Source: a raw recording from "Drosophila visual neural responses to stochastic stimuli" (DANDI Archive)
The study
The authors image neurons of the motion-detection circuit in the optic lobe of living fruit flies by two-photon microscopy during visual stimulation. They alter ion channel expression in single cell types to ask how the timing of excitatory and inhibitory inputs to the direction-selective T4 and T5 cells relates to speed tuning.

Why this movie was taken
It is one of many recordings, here from a female control fly with no manipulation listed (Tm3_GC6f), of the kind that can be compared with flies carrying altered channels. Tm3 neurons, excitatory medulla inputs to T4, express GCaMP6f (brighter when calcium rises; excitation 930 nm). There is one fluorescence panel, in greyscale. The clip is an excerpt (raw frames 8849-9628 of 10105), 4 raw frames averaged per movie frame, about 0.31 s apart, 0 to 59.69 s; this uses the stated 13 Hz, though the series header says 3 Hz. Averaging hides faster changes. Frames appear already motion-corrected, which can leave black margins and jumps; no bleaching correction; 1 px smoothing, fixed contrast, enlarged 2x. Scale and orientation are not recorded. What was shown to the fly during the clip is not stored; horizontal stripes or uniform flicker are probably stray stimulus light. The clip was not chosen for its content and may be uneventful.

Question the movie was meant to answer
Does calcium in Tm3 neurons of a control fly change during a visual-stimulus session, and if so where and how fast?

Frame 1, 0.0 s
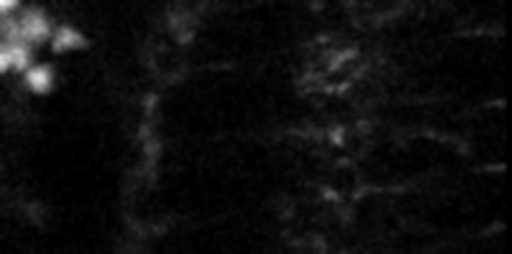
Tm3 neurons carry brightness-increase (ON) signals through the columns of the fly's medulla. From other work, each has a soma in the medulla cortex and an axon with arbors in several medulla layers, gathers L1 input from several neighbouring columns [PMC4496578], excites T4 dendrites in layer M10, and ends in the lobula. Photoreceptors signal light with histamine, which inhibits L1; L1's glutamate in turn inhibits Tm3, so brightening releases Tm3 to depolarise. GABA receptors share in making this ON response, so L1's glutamate is not the whole mechanism [PMC6845231]. Calcium entering at its terminals supports transmitter release, and how quickly this excitation rises and decays should help set the speeds T4 prefers. This control recording asks whether, where and how fast that calcium changes.

At the start, GCaMP6f outlines a compact cluster of bright, rounded bodies, probably somata, a narrow faint layer of neurites, and a broader, patchy layer with brighter varicosities. Thin processes running roughly parallel beyond the broader layer are probably Tm3 axons in neighbouring columns. Without recorded orientation, I can't assign layer numbers, though a first neurite layer so close to the somata is probably distal medulla.

Most neurites are dim, consistent with low calcium, but one frame gives no baseline. The bright cell bodies may simply contain more indicator, so they need not be more active.

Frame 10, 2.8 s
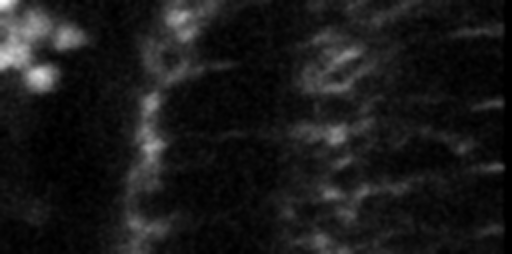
Calcium now rises in Tm3 neurites, most strongly in the narrow layer. After a slight dimming to its lowest point near 1.8 s, this layer has more than doubled by 2.5 s and is about four times as bright by 2.8 s. The broader layer and axon segments rise less in proportion and slightly later, most clearly at 2.8 s. The nearby somata have not brightened at 2.5 s, when the narrow layer is already well up, which argues against a general gain in light or indicator signal. They begin to gain, by a fifth to a third, only at 2.8 s, a frame also smeared by movement.

Neurites all along the narrow layer brighten together, so many neighbouring columns were probably driven at once. A wide brightness increase, releasing Tm3 from inhibition by L1's glutamate, would do this; so would wide flicker, which an ON-selective cell would turn into a net rise. The stimulus is unknown. Depolarisation would then open voltage-gated calcium channels in the arbors. The difference between layers may reflect channel density, calcium clearance or indicator level. The onset takes about a second or less, blurred by GCaMP6f kinetics and frame averaging. The layer's earlier faintness thus partly reflected low calcium.

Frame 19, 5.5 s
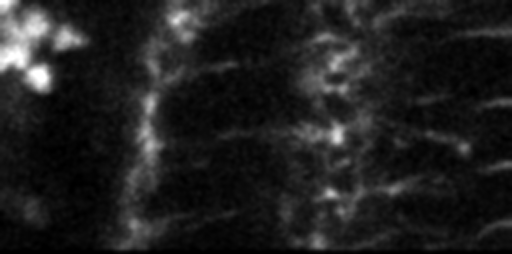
Tm3 arbors of the narrow layer hold the raised calcium they reached around 3 s, with only small fluctuations. Since GCaMP6f usually decays within about a second, a plateau lasting over 2 s points to continuing depolarisation and calcium entry. The rise at 2.8 s was therefore lasting, and not an effect of the movement that smeared that frame.

The rest of the cell is still climbing. The broader layer gains about a third between 2.8 and 5.5 s, partly as its loops and varicosities sharpen, and new lengths of axon appear between the layers. The somata brighten gradually by about 30–40%. Calcium may be accumulating slowly in these large cell bodies while the thin arbors are already at their plateau. The brain also moves in the field, and somata and neurites look crisper at 5.5 s, so a small change of plane probably adds to these later gains.

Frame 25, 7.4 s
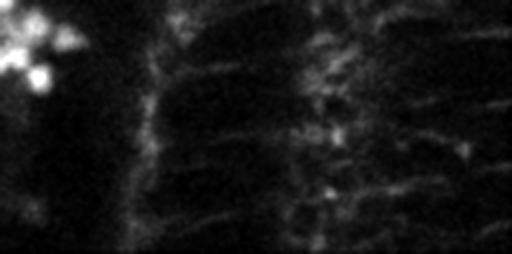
Calcium in the Tm3 arbors probably falls at the end of this interval. The narrow layer keeps its brightness, with small fluctuations, until about 7.1 s, then dims along most of its length by 7.4 s. The brightest varicosities of the broader layer and several distal axon segments dim with it, while the somata stay bright, so a general loss of light or indicator signal is unlikely.

A drop within one 0.3 s frame is compatible with GCaMP6f's decay once drive stops. If Tm3 repolarises, perhaps because L1's glutamatergic inhibition returns, voltage-gated channels close and pumps and buffers clear the calcium, faster in thin neurites than in somata. Such a fall would favour sustained calcium entry as part of the earlier plateau.

The plane also shifts at 7.4 s, however: the broader layer's loops change shape and one axon shows a longer stretch. Some of the dimming may therefore be neurites leaving focus, and one frame cannot show whether the fall lasts.

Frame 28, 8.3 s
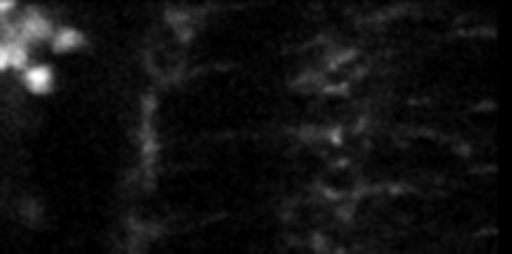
Tm3 calcium continues the fall that began at 7.4 s. The narrow layer's arbors are down to about half of their 7.1 s brightness by 7.7 s and fade a little further by 8.3 s, so the fall is lasting. The broader layer and distal axons lose somewhat less. Repolarisation that closes calcium channels, followed by clearance through pumps and buffers, is the likeliest cause, and the later, slower fading fits the tail of that clearance.

Movement also contributes. The brain shifts sideways between 7.4 and 8.0 s, the broader layer's varicosities rearrange, and the clustered somata dim by more than a quarter. The isolated soma loses only about an eighth over the same time, far less than the arbors, so a change of plane alone would not explain why the narrow layer falls most. Somatic calcium, with a large volume behind relatively little membrane, would also be expected to clear more slowly.

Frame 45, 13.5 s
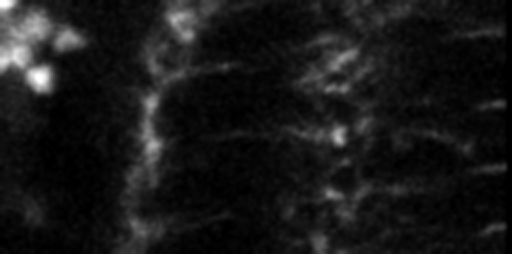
Calcium rises again in the Tm3 arbors, and the case is strong. The narrow layer fades on to a low near 10.5 s and is still dim at 11.7 s. It then brightens along its whole visible length, most steeply between 12.0 and 12.3 s, and is higher still by 13.5 s. At 12.6 s the neurites keep much the same shapes as at 9.2 s, yet the narrow layer is about twice as bright and the somata hardly differ. A focus shift should not favour one layer like this. A brief dip at 12.9 s runs through all the neurites but not the somata, so calcium probably fluctuates within the raised phase. By 13.5 s some sharpening of somata and axons suggests that movement adds to the late increase.

Tm3 neurons in many columns were therefore probably depolarised together, opening calcium channels in their arbors. The broader layer and distal axons rise less, again suggesting a compartment difference.

Rises near 2.5 and 12 s, with a fall near 7.4 s, would fit alternating stimulus phases of about 5 s each, whether light and dark or flicker and steady light, though the stimulus is unknown.

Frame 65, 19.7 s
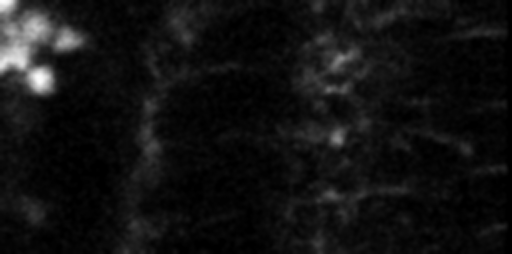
Tm3 arbors hold raised calcium until about 17.2 s and then lose it together, most strongly in the narrow layer. That layer drops by almost a third by 17.5 s, is less than half as bright by 18.5 s and is fainter still at 19.7 s, along its whole visible length. Axon segments and the broader layer's varicosities dim less and more slowly. The somata are as bright at 17.5 s as before and lose only about an eighth to a quarter by 19.7 s, and most neurites keep their shapes, so loss of focus cannot easily explain the fall, although small rearrangements in the broader layer at 19.7 s suggest some late movement.

The Tm3 neurons have probably repolarised across many columns, perhaps as L1's inhibition returns, closing calcium channels while pumps and buffers clear the arbors over roughly 2 s. The raised phase lasts far longer than GCaMP6f's own decay, implying continued calcium entry. In other work Tm3 responds transiently to light steps [PMC6845231], so a single step is an incomplete explanation; input such as flicker may have kept changing during it.

This second fall comes about 10 s after the first, strengthening the case for alternating phases of about 5 s, though two cycles cannot prove periodicity.

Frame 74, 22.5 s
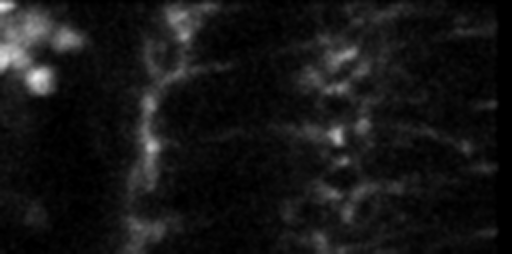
Tm3 calcium rises a third time, again most strongly in the narrow layer. The arbors there stay low until 21.8 s, almost double along most of the layer by 22.2 s and gain slightly at 22.5 s, when a branch leaving the layer also stands out. The somata do not brighten, and if anything dim slightly, so a general signal gain is unlikely. The broader layer's varicosities and the distal axons rise by about half. The brain shifts sideways and some broader-layer loops reshape, so movement may contribute there.

Many columns were probably released from inhibition together, with calcium channels opening and most of the signal gained within about 0.3 s. Rises near 2.5, 12 and 22 s strengthen the case for a roughly 10 s cycle, probably stimulus-driven.

Because the narrow layer lies between the somata and the broader layer, it may be distal medulla, perhaps M1, where L1 also arborises and Tm3 has dendrites [PMC6845231]. If so, its strong signal reflects calcium in a mainly input arbor, not output to T4 in M10.

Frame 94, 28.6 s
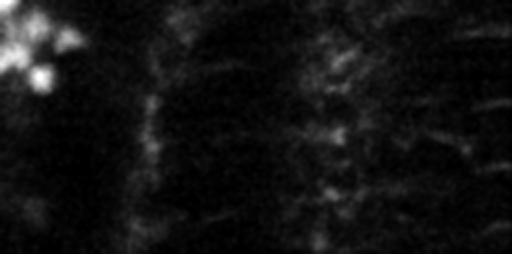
Tm3 neurons hold their third phase of raised calcium until about 27.1 s and then lose it. The narrow layer and its side branch stay bright for almost 5 s, apart from brief dips, then lose a third of their signal in 0.3 s, dim along their whole length by 27.7 s and are fainter still at 28.6 s. The somata stay bright and neurites largely keep their shapes, so calcium clearance after repolarisation explains this better than loss of focus. Falls near 7, 18 and 27 s now match the spacing of the rises, making a roughly 10 s drive to many columns likely.

The broader layer falls less and later: from 27.1 to 27.7 s it loses about a quarter, against almost half in the narrow layer, and it is clearly weaker at 28.6 s. Its arbors may clear calcium more slowly or keep channels open longer, though a small movement could mimic this lag.

The somata brighten gradually up to about 27 s and lose only about a tenth by 28.6 s. Slow somatic calcium accumulation is a good explanation, as the cell bodies also climbed during the two earlier raised phases, but their edges also sharpen, so focus probably contributes.

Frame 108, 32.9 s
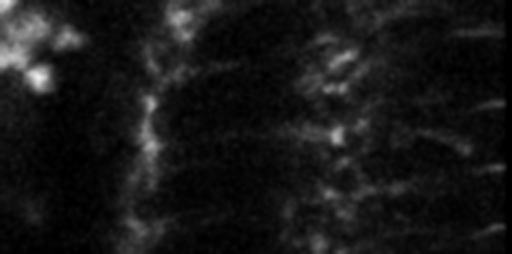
Tm3 calcium rises for the fourth time, at the moment the 10 s cycle predicted. The narrow layer's arbors keep fading to a minimum near 31.1–31.7 s, brighten along their whole length by 32.3 s and brighten again by 32.9 s, when side branches also stand out. The rises now fall near 2.5, 12, 22 and 32 s, so a regular stimulus probably releases many columns from inhibition together, opening calcium channels in their arbors. The broader layer and some axon segments recover more weakly and are clearest at 32.9 s. Slight sharpening and sideways movement of the brain may add to this late part.

The somata dim gradually, by about 30%, until about 31.4 s. They scarcely recover by 32.3 s, when the arbors have already more than doubled, which again argues against a general gain, and have regained only a little by 32.9 s. Their slow dimming after the arbors' fall could be delayed somatic calcium clearance, mirroring the gradual rise that ended near 27 s. The clustered somata also blur somewhat, so a small loss of focus may contribute.

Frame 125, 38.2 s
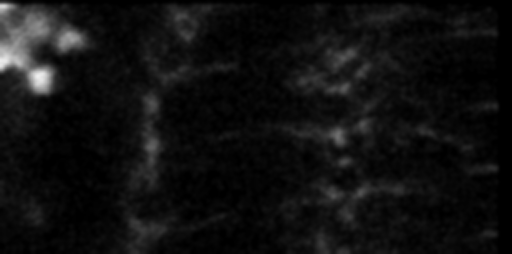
Tm3 neurons hold their fourth phase of raised calcium until about 36.9 s and then lose it. The narrow layer's arbors stay bright through a movement-blurred moment at 33.8 s, lose almost a third of their signal by 37.2 s and are much fainter at 38.2 s. Side branches, broader-layer varicosities and distal axons fade too, with the broader layer slightly behind. Neurites mostly keep their courses, so calcium clearance after shared repolarisation is the likeliest cause, although a sideways shift beginning near 37.2 s may exaggerate it. Falls near 7, 18, 27 and 37 s continue the roughly 10 s cycle.

The isolated soma brightens gradually from 32.9 s to a peak at 36.3–36.9 s. It then dims only by about a sixth, unevenly, while the arbors lose more than half. Because every raised phase so far has brought this slow somatic rise, delayed somatic calcium now looks more plausible than focus alone: the large cell body probably fills and clears more slowly than thin neurites. The clustered somata drop faster as the brain shifts, so movement matters more there. The somata are therefore not a perfectly calcium-independent reference.

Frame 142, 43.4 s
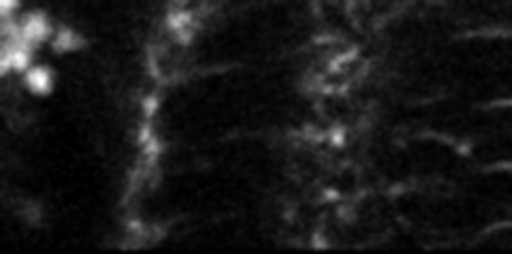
Tm3 calcium rises for the fifth time, again on the predicted schedule. The narrow layer's arbors lose what remained of the last phase by 39.1 s, recover only slightly around 40.6 s, reach their minimum at 41.5–41.8 s, then more than double within 0.3 s and are brighter along most of their length by 42.5 s. With rises near 2.5, 12, 22, 32 and 42 s, a regular stimulus probably depolarises many columns together, opening calcium channels within a fraction of a second.

At 41.5 s the broader layer and distal axons also dip, and the somata dim by about a fifth from their 40.6 s level. Deeper repolarisation just before the rise could lower calcium throughout the cells, but brief loss of focus is equally likely. The narrow layer's gain at 42.5 s is safer evidence: it far exceeds its 40.6 s level, while the broader layer merely returns to its own and the somata stay slightly dimmer.

By 43.4 s varicosities, axons and side branches brighten too, but the brain has shifted, somata have sharpened and new neurites have appeared, so movement probably adds to this later increase.

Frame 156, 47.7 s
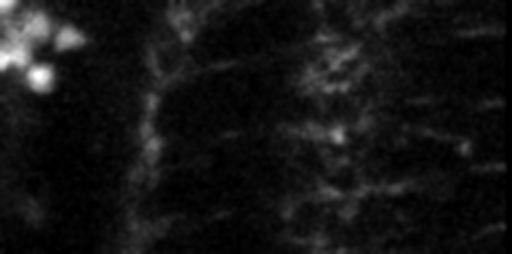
Tm3 neurons hold their fifth phase of raised calcium until about 47.1 s and then begin to lose it. A dip at 45.5 s passes through the narrow layer, varicosities and axons together, by about 15%, and is gone at 45.8 s. The neurites keep their arrangement and the somata hardly change, so this is more likely a brief shared fall in calcium, from input that varies within the phase, than movement. The narrow layer's arbors then lose a third of their signal by 47.4 s and are dimmer still at 47.7 s, along their whole length and on the same course, which fits shared repolarisation followed by calcium clearance. Falls near 7, 18, 27, 37 and now 47 s extend the roughly 10 s cycle.

The broader layer dims less. One of its varicosities had already faded by 47.1 s as a continuous neurite emerged beside it, so a change of plane explains that local loss better than calcium.

The isolated soma again brightens, unevenly, to about 46–47 s and dims only slightly as the arbors fall. This recurs in every raised phase so far and supports slow somatic calcium accumulation, though its fuller outline means focus may contribute.

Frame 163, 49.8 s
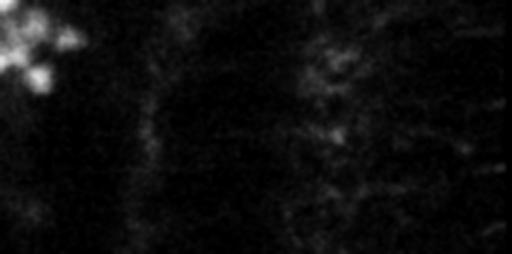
Tm3 neurons complete their fifth calcium fall, so the drop at 47.4–47.7 s was lasting. The narrow layer's arbors lose most of their signal by 48.0 s and then fade more slowly and unevenly, with a small, brief recovery at 48.9 s. This fast-then-slow course fits shared repolarisation across columns: calcium channels close, pumps and buffers clear most of the calcium within about a second, and the remainder takes longer. The broader layer and distal axons fade less, and their brightest varicosity is still prominent at 49.5 s.

At 49.8 s the narrow layer dims again to its lowest level of the interval. Side branches almost vanish, and axons, varicosities and the isolated soma weaken in the same 0.3 s frame. A small loss of focus may sharpen this step, but the signal is now so weak that noise alone moves it noticeably, and the direction fits the tail of calcium clearance. Until then the isolated soma had dimmed only slightly while its arbors were already low, which still fits slower somatic clearance.

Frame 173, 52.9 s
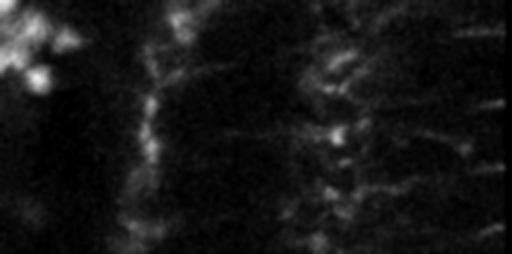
Tm3 calcium rises for the sixth time, again as the roughly 10 s cycle predicts. The narrow layer's arbors stay low through 52.0 s, apart from small fluctuations such as a slight gain at 50.5 s. They then double along the layer by 52.3 s and are brighter still at 52.9 s. The somata barely change at first and gain little by 52.9 s, so a general signal gain is unlikely. A regular stimulus probably releases many columns from inhibition at once, and calcium channels open in the arbors within a few tenths of a second.

The broader layer changes much less at 52.3 s; its varicosities and the distal axons brighten mainly by 52.9 s. Late gains there have recurred across cycles. Voltage should spread along the cell in milliseconds, so a real lag would point to local differences in calcium entry, buffering or indicator response. Sharper neurites and side branches at 52.9 s suggest that focus also contributes.

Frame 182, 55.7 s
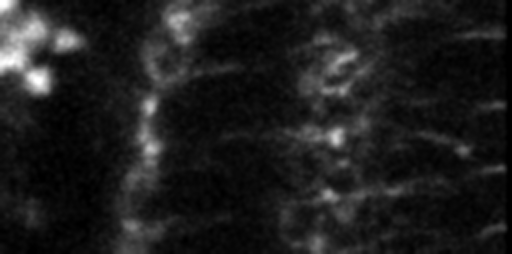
Tm3 neurons hold their sixth phase of raised calcium. The narrow layer's arbors gain a little more by 53.2 s and stay bright along their length to 55.7 s. Brief dips of about a fifth, at 53.8 and 55.4 s, pass through the narrow layer, the broader layer and the distal axons together and then reverse. The neurites keep their arrangement and the somata stay steady during them, so calcium probably fell briefly throughout the arbors, as it would if the visual input kept changing. A plateau of about 3 s outlasts GCaMP6f's usual decay, so the arbors are probably still depolarised on average, with calcium entry balancing clearance. The broader layer and distal axons follow the same plateau, and the sharper loops and longer axon stretches at 55.7 s fit a slight change of plane.

The somata meanwhile brighten slowly: the isolated one and its clustered neighbours gain about a quarter to a third between 52.9 and 55.7 s, mostly after the arbors have reached their plateau. The same slow climb accompanied each earlier raised phase, which strengthens the case for somatic calcium accumulation, expected where a large volume has relatively little membrane. The isolated soma changes little in outline, which makes focus a weaker explanation, though somata and neurites both look crisper in the last frame.

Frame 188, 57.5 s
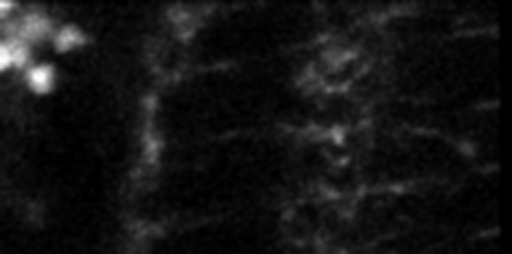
Tm3 neurons hold their sixth phase of raised calcium until about 56.9 s and then lose it, again on the roughly 10 s schedule (falls near 7, 18, 27, 37, 47 and now 57 s). The narrow layer's arbors drop along their whole length by 57.2 s and are down to little more than half by 57.5 s. Small movements recur here, but they help the comparison. The broader layer's loops take nearly the same form at 56.0 and 57.2 s, and again at 56.3 and 57.5 s, yet in each pair the narrow layer is clearly dimmer in the later frame. Shared repolarisation, with calcium channels closing and pumps beginning to clear the arbors, therefore explains most of this first, steep step better than focus does.

The broader layer and distal axons dim less, as in earlier cycles. The isolated soma stays about as bright as at 56.3 s, which argues against a general signal loss and fits slower somatic clearance.

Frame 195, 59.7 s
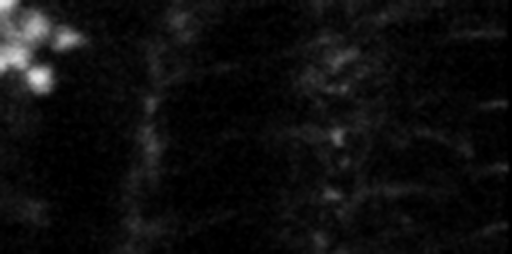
Tm3 neurons complete their sixth calcium fall, in a slower tail than the first drop. The narrow layer's arbors keep fading throughout, by about a fifth to 58.2 s and by almost half to 59.7 s, while keeping their course. Complete clearance therefore takes over 2 s; pumps probably remove the residual calcium slowly as buffers release it. The broader layer, already reduced, changes little until about 58.2 s and then weakens with the axons between the layers, repeating its later decline.

The isolated soma stays near its plateau until about 58.2 s, more than a second after its arbors began to fall, and dims with its neighbours by 59.7 s, fitting slower somatic clearance. The most distal axon lengths stay visible, so a uniform signal loss is unlikely, though a small shift of plane may contribute.

Overall, this control fly's Tm3 calcium rises and falls every 10 s or so, most strongly in the narrow layer, with most of each rise gained within about a second. A regular stimulus is the probable cause, but remains unconfirmed.

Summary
Tm3 neurons carry ON signals through the medulla. From other work, brightening relieves L1's glutamatergic inhibition, with GABA receptors sharing in the ON response [PMC6845231], so Tm3 depolarises, calcium channels open in its arbors and its terminals excite T4. Here, Tm3 calcium rose near 2.5, 12, 22, 32, 42 and 52 s and fell near 7, 18, 27, 37, 47 and 57 s, a cycle of 10.0 s. The narrow layer's arbors changed most, roughly threefold, and together along their visible length, so many columns were probably driven at once. Most of each rise came within about a second. Raised phases lasted about 5 s, longer than GCaMP6f's usual decay, implying continued calcium entry, and carried brief dips shared by all neurites. Falls were quick at first, then tailed off over about 2 s as pumps and buffers cleared the remainder. The broader layer and distal axons changed about twofold, the broader layer slightly later. Somata followed slowly in every cycle. Brain movement altered some details, especially in the clustered somata (7.7–8.3 s and after 37.2 s), but does not explain the cycle.

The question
Yes: Tm3 calcium changes repeatedly in this control fly, most strongly in the narrow layer and more weakly in the broader layer and distal axons. The clearest rises are 12.0–12.3, 21.8–22.2 and 52.0–52.3 s; the clearest falls are 7.1–7.7, 17.2–18.5, 27.1–27.7 and 56.9–57.5 s. Another recording of this fly and two other control flies also show cycles of about 10 s, which supports a timed stimulus. True speed stays uncertain, because averaging and GCaMP6f kinetics blur onsets. At the header's 3 Hz all durations would be about four times longer; the round 10 s cycle favours 13 Hz but does not prove it. Stimulus, layer identities and hence any effect on T4 remain unknown.

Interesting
1. Tm3's narrow layer responds more strongly than its broader layer. If the narrow layer is M1, it is mainly an input arbor. Arbors may differ in calcium channels, buffering or synaptic input. The difference is certain in fluorescence, including relative change, but its cause is not, since indicator level, baseline and background differ. Layer markers, a calcium-insensitive red reference and voltage imaging would test this.

2. Tm3 somata brighten slowly and dim after their arbors in all six cycles, following them by about 1–1.5 s. Large cell bodies with relatively little membrane may fill and clear slowly. I am fairly confident of the delay, less so of its size, because focus also changes and the brightest somata reach the display's ceiling. Volumetric imaging with a red reference would settle it.

3. Tm3 arbors keep raised calcium for about 5 s, although Tm3 responds transiently to 5 s light flashes in other work [PMC6845231]. The session's stimuli are described as stochastic, so these phases may be flicker, not steady light. The shared dips, at 12.9, 45.5, 53.8 and 55.4 s for example, occur at different points in each cycle, as varying input would produce. The plateau and dips are secure; their cause is a guess. Comparing single steps with flicker, using voltage and calcium indicators and stimulus timestamps, would distinguish these.

